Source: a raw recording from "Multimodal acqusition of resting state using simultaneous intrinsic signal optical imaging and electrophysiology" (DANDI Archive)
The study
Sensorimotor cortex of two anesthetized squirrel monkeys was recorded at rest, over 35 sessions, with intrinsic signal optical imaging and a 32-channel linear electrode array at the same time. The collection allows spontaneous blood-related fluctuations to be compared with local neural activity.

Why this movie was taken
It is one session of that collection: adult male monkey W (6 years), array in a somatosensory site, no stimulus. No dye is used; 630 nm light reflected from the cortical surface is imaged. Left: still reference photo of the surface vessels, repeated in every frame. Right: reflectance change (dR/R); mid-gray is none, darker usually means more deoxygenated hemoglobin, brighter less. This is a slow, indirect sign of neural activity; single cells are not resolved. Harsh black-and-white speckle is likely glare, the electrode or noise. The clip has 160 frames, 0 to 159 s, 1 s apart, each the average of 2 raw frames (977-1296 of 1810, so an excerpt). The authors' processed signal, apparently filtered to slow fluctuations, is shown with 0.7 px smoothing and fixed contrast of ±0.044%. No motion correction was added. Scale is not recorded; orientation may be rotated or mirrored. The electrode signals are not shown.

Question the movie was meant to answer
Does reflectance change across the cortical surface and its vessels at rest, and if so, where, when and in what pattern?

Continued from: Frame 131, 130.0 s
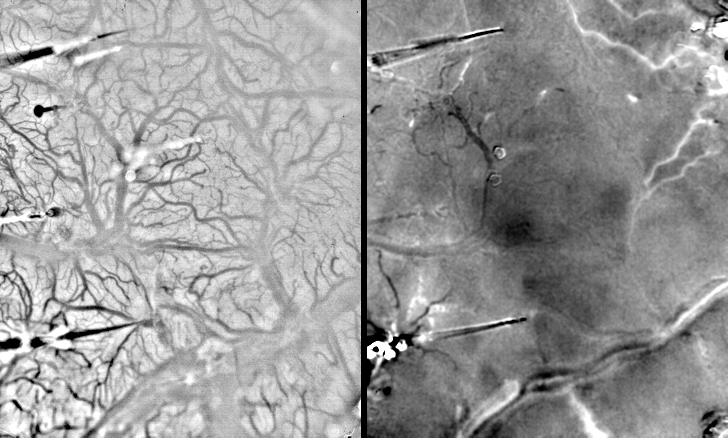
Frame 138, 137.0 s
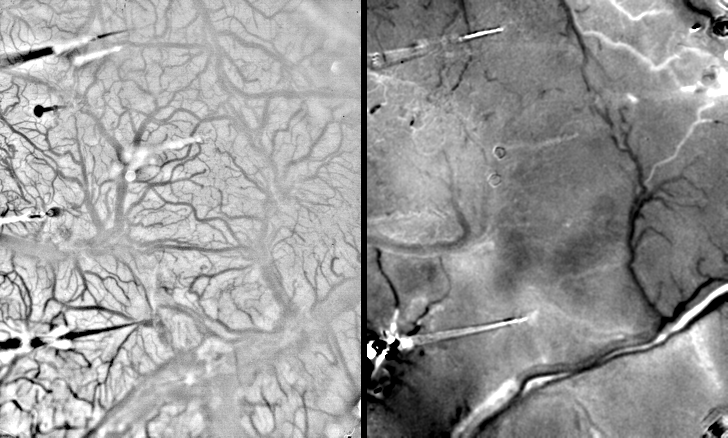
The curved vein's tree turns from carrying bright blood to looking strongly deoxygenated, vessels first. A dark line appears near the confluence by 132 s. The lower trunk is dark by 134 s, and the upper trunk and enclosed twigs deepen through 137 s. The enclosed tissue stays bright until about 135 s and dims only afterward, so the vein is not simply draining that patch: its last deficit had ended by about 125 s. Pooling of blood, arterial dilation or dark blood from other territories fit better. The side tributary stays bright but thins, again implying a separate input.

The central foci peak around 131–133 s and merge into a broad deficit. It then clears at the trunk's very end and on the array side, leaving remnants just beyond the trunk's end and toward the curved vein, consistent with inflow recovering unevenly.

The left-hand branching vein clears by 134 s as its tissue rises into surplus, and the tributaries near the fork then darken, fitting drainage downstream. The shafts reverse contrast, but slight movement cannot easily darken twigs running in all directions, and it has not tracked the vessels.

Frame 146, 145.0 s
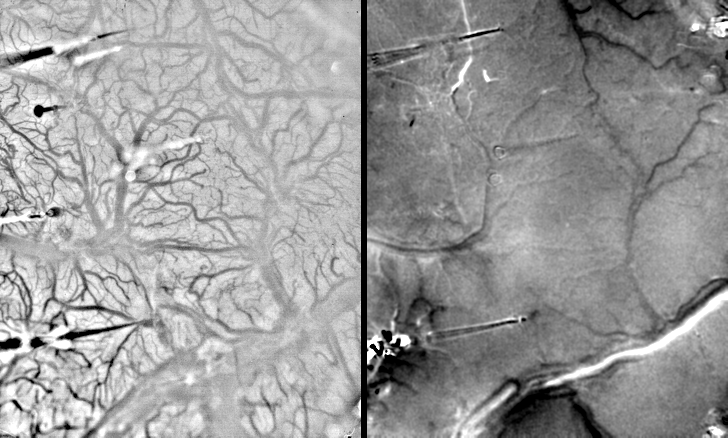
The cortex refills the central and enclosed deficits while the left-hand territory loses its surplus. The central patch toward the curved vein fades by 141 s; the focus just beyond the horizontal trunk's end deepens again slightly at 137–140 s and lasts until about 142 s, so neighboring patches recover separately.

Inside the curve, tissue is still dark at 140–141 s as its twigs fade, then rises above baseline by 144–145 s. Vessels that led their tissue into darkness now also lead it out by a second or two. Dilating arterioles followed by extra inflow fit this better than drainage, though mixed venous sources remain possible.

The side tributary and the upper-cortex branches lose their brightness by about 142 s and turn dark by 144–145 s, so the distant input reverses separately. Above the trunk, an upper tributary stretch brightens from 141 s while its downstream stretch darkens, consistent with successive blood parcels in a vein. The large vessel's bright band widens; movement could contribute, though the shafts' shifts have mostly not matched it.

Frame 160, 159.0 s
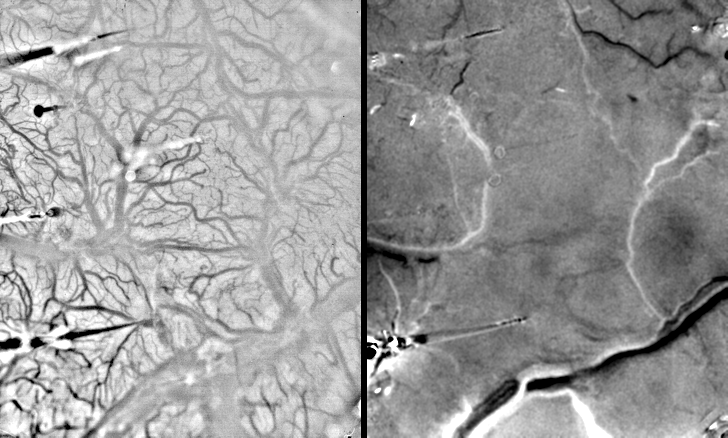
The curved vein passes from deoxygenated to well-oxygenated blood as the tissue it encloses falls from surplus into deficit. That tissue is still bright at 150 s, when the vein is darkest in this stretch; it dims from 152 s into a dark focus by 157 s. The lower trunk is faintly bright by 154 s while the side tributary is still dark, and both are bright by 157–159 s. Across the movie the vein has mostly run opposite to this patch, about 3–4 s behind it, so it is probably not just passing on the patch's blood; constriction, dilation or blood from other territories could produce the opposition.

The left-hand branching vein's bright parcel moves from its upper stretch by about 152 s to its stem and the horizontal trunk by 157–159 s. Its stem has followed the left-hand tissue by about 7 s across the movie, the clearest case of delayed drainage. Central surplus peaks around 147–150 s, then fades as fine vessels darken. A deficit beside the array comes and goes, with bright vessels inside it.

Overall, resting cortex shows local oxygen swings over seconds, echoed later in one vein and opposed in another; their neural cause needs the electrode record.

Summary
Resting cortex balances oxygen use against blood inflow locally, and its vessels change with it. At 630 nm, darkening probably reports more deoxygenated hemoglobin. Over 159 s, neighboring territories rose and fell separately, often reversing within about 5-15 s. The left-hand territory above the horizontal trunk was in surplus at 33-37 s and 96-99 s, and in deficit at 54-57 s and 106-114 s; its upper part was also dark at 75-82 s. A focal deficit there began as beaded points at 48 s, stayed at the display's floor from 49 to 55 s and cleared by about 58-59 s. Deficits then appeared around the trunk at 60-69 s, followed by a bright rebound at 74-78 s. Central cortex had deficits at 89-99 s and 130-133 s. The left-hand vein's stem followed its tissue by about 7 s (correlation 0.69), as delayed drainage should. The curved vein did not: it ran opposite to the patch it encloses, 3-4 s behind (correlation about -0.7), so it carries blood from elsewhere or changes caliber. Some fine vessels changed before their tissue, so arteriolar dilation or constriction may contribute.

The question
Yes: reflectance changes at rest, in both tissue and vessels. Tissue changes as patches around the trunk, centrally and inside the curved vein; vessels change along individual branches, sometimes upstream first but often too fast at 1 s sampling to show direction. The 52 s frame shows the focus and its dark draining stem; 88 s shows bright left-hand branches beside a dark stem; 110 s shows opposed territories; 159 s shows the curved vein bright around dark tissue. The movie answers where and when clearly, but the pattern only partly. The field average is held nearly constant in every frame, so a drift shared by the whole cortex is invisible and some opposition between patches is forced. About 95% of the fluctuation power lies below 0.09 Hz, so filtering may shape the rhythm and overshoots. The shafts' small shifts explain little of the large vessel's bands, but its own movement or caliber change is not excluded. Arteries are not securely separated from veins. Neural cause is not answered.

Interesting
1. The 48-58 s focus began as beads along one tributary and darkened that tributary's stem. It could be a small tissue unit sharing one drainage vessel, with a burst of oxygen use or a brief fall in inflow. I am fairly sure of the event, unsure of its cause and, because the display saturates, of its depth. Multiwavelength imaging with laser speckle and an electrode in the focus would separate these.

2. The trunk seems to carry unmixed side-by-side streams: its two edges are uncorrelated at the same moment, and its near edge follows a joining tributary within about a second. The curved vein looked similar at 103-104 s. One vein may thus report several territories. Confidence is moderate for the trunk, lower for the large vessel; a parallel artery is the main alternative. A dye bolus injected into one tributary would test this.

3. Thin vessels near the array often oppose their tissue: bright in dark tissue at 88 s, dark as tissue brightens at 108-110 s, and dark at 23-28 s before a deficit. They could be veins with delayed blood or arterioles controlling supply. Their best match to the tissue, 10-12 s later, is weak and no clearer than chance, so I cannot choose. Flow direction and diameter from two-photon imaging, alongside oxygen measurements, would decide.

